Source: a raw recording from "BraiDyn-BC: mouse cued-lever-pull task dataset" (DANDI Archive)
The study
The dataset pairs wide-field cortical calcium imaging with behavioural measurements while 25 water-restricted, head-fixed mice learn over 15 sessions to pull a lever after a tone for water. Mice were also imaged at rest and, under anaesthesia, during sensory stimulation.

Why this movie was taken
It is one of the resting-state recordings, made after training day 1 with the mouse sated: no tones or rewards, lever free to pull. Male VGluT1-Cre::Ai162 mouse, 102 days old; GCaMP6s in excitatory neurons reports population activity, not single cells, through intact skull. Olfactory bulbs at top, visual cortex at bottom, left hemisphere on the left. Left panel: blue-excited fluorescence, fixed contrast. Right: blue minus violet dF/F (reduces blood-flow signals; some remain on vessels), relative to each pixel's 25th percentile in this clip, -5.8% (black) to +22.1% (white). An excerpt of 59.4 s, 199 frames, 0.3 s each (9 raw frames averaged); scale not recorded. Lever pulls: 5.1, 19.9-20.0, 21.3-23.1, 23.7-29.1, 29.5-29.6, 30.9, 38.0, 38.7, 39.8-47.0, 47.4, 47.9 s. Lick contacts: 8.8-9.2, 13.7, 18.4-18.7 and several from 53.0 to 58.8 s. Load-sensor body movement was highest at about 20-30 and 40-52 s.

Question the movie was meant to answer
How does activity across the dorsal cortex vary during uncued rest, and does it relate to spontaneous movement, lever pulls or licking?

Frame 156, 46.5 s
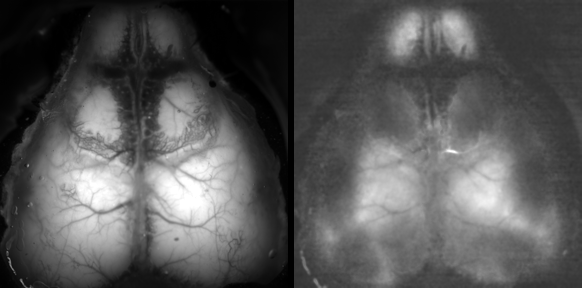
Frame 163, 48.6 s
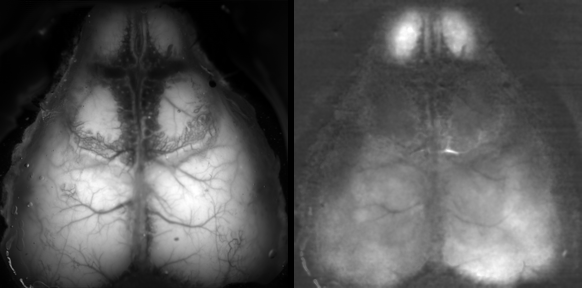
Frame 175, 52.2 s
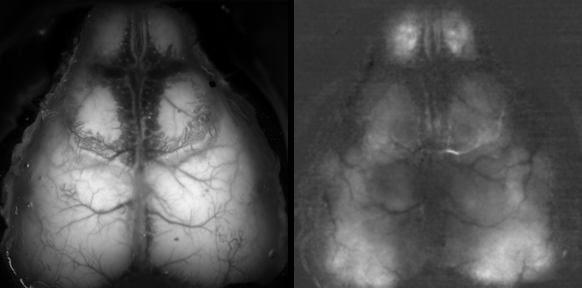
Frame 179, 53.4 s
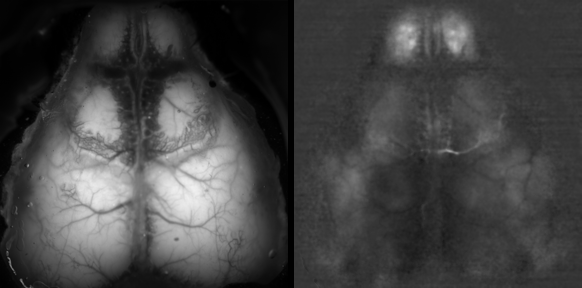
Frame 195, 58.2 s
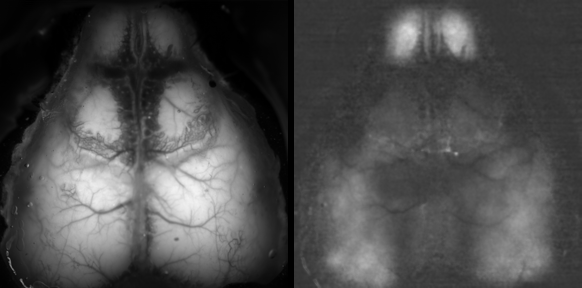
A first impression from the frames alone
The normally locked bulbs uncouple, the left losing its signal first and the right later. Frames: both bulbs are bright at 48.6 s, the left more. At 49.2-50.7 s the left is weak beside a bright right bulb, and both are bright again by 52.2 s. The notes give a correlation of 0.98 before this. Shared sniffing or arousal cannot dim one side alone. Inference: transient closure or unequal airflow of one nostril, or lateralised central feedback to the bulb. A blood artefact limited to one bulb is possible but would have to appear and clear within about 3 s.

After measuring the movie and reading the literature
Two smell centres briefly dim in turn
Once in a one-minute recording of one mouse, the left and right olfactory bulbs, which otherwise brightened and dimmed together, came apart for about three seconds: the left lost its raised activity while the right brightened, then the right lost its own; interrupted air through one nostril and then the other would explain this, but airflow was not measured.

What cannot be tested here comes first: nostril airflow, nose and paw position, and the violet trace itself are absent from this movie, so the cause is inferred. It is also one event, in 1 of 6 movies and 1 of 4 mice.

The two olfactory bulbs rise and fall together for the first 48 s (r=0.987, residual SD 1.06%). Then, while movement is high and after the lever is released, they come apart. The left falls from 18% to 1.5% by 49.8 s while the right climbs from 12% to 17%. The right then falls to 1.7% at 51.6 s as the left recovers, and both are near 8-11% at 52.2 s. The mismatch peaks at 15 SD and holds for three box placements. The right-only dip is briefer, about two frames.

The processing is unlikely to have made it. Averaging nine raw frames can blur timing but cannot send two bulbs in opposite directions; a fixed per-pixel baseline rescales a pixel for the whole clip; smoothing is 1 px; no box pixel is clipped low during the event. The projection mixes depths and cell types, so mitral and tufted cells cannot be separated. Excerpting one minute of a ten-minute session means that rarity cannot be estimated. The blue channel alone shows the event, implied violet asymmetry stays below 0.7%, and image shift is below 0.1 px.

The left fall covers the whole box and ends in the bulb's ordinary range, so a drive seems to have been lost. Air through its own nostril is the obvious side-specific drive: plugging a nostril lowers basal glomerular calcium on that side (PMC13116878), and nose deflection accompanies unequal airflow in rats (PMC4887653). I give sequential airflow interruption about 70%. Against it, the plug study saw no change in the other bulb, whereas here it rose; the left fell about 1.5 times faster than in ordinary dips; the left was already leading from 47.4 s; and the other vigorous bout shows no split. Lateralised central control keeps about 15%. Right-over-left cortical activity would suit touch to the left face, but a similar lean at 22-24 s came without a split.

None of five other movies has a frame above 5% or opposite changes above 2%, although two show brief, small drops in correlation. Nearest known is the nostril-plug result; what is left as new is a spontaneous, seconds-long, side-alternating case. The source paper passages read give no left-right bulb comparison.

Decisive test: the same session's face and upper-body videos at 48-53 s, and a scan of all the resting recordings for bulb residuals beyond 5%.

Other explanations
(1) Lateralised central control (centrifugal feedback or interbulbar inhibition): about 15%. For: the right bulb rises as the left falls, which plugging does not predict; the left fall is steeper than usual; right exceeds left in lateral cortex from 48.3 s (L-R to -4.9%, SD elsewhere 1.14) and visual cortex around 48.3-48.9 s (to -6.0%, SD 2.07). Against: the right bulb then dips too, and outside the event cortical asymmetry does not follow bulb asymmetry (r -0.41 to -0.01). (2) One-sided odour or air puff holding the right bulb up: about 8%; needs a second event for the right-only dip. (3) Blood-flow, motion, shadow or display artefact: about 4%; see the blue-only, violet, shift and clipping checks. (4) Local pathological event such as seizure or spreading depression: about 3%; recovery in 3 s and a fall only to ordinary levels argue against it. The right-sided cortical lean would suit contact with the left face (within the airflow account), but the same-sign lean also occurs at about 22-24 s with no bulb split (a check plot), so it is weak.

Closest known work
Nearest: PMC13116878 (passages opened): awake head-fixed mice, one nostril plugged; same-side basal glomerular calcium falls reversibly, other side unchanged. Same: one-bulb loss of baseline signal. New here: no manipulation, seconds not tens of minutes, the other bulb rises, then dips itself. PMC4887653 (opened): nose deflection accompanies left-right airflow differences in head-restrained rats; no bulb recording. PMC3166066 (opened): cites Philpot 1997, mitral/tufted activity attenuated after naris closure (1997 paper not read). PMC3610170 (opened): awake mitral/tufted population calcium fluctuates globally with sniffing; no left-right split seen in the passages. PMC11540595 (opened): separate nostril odour stimulation; each side projects to its own bulb and the septum limits transfer. No paper returned by my searches described a spontaneous seconds-long alternating loss; search covers titles and abstracts only.

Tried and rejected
Blood-flow artefact (blue alone shows it; implied violet L-R at most 0.67%); motion or focus shift (at most 0.06 px); duplicated frames; display clipping (no low clipping in the event, 5% high at 48.6 s); a choice of box (three boxes); a local patch of the left bulb (100% of box pixels fell); a lasting link of bulb to cortical asymmetry; repeats elsewhere (0 of 5). My earlier statement that the left fall was only about 1.3 times ordinary falls was too weak: it is 1.4 times per frame and 1.5 times over 0.9 s. Two planned searches, on grooming and on mesoscale bulb imaging, could not be run.

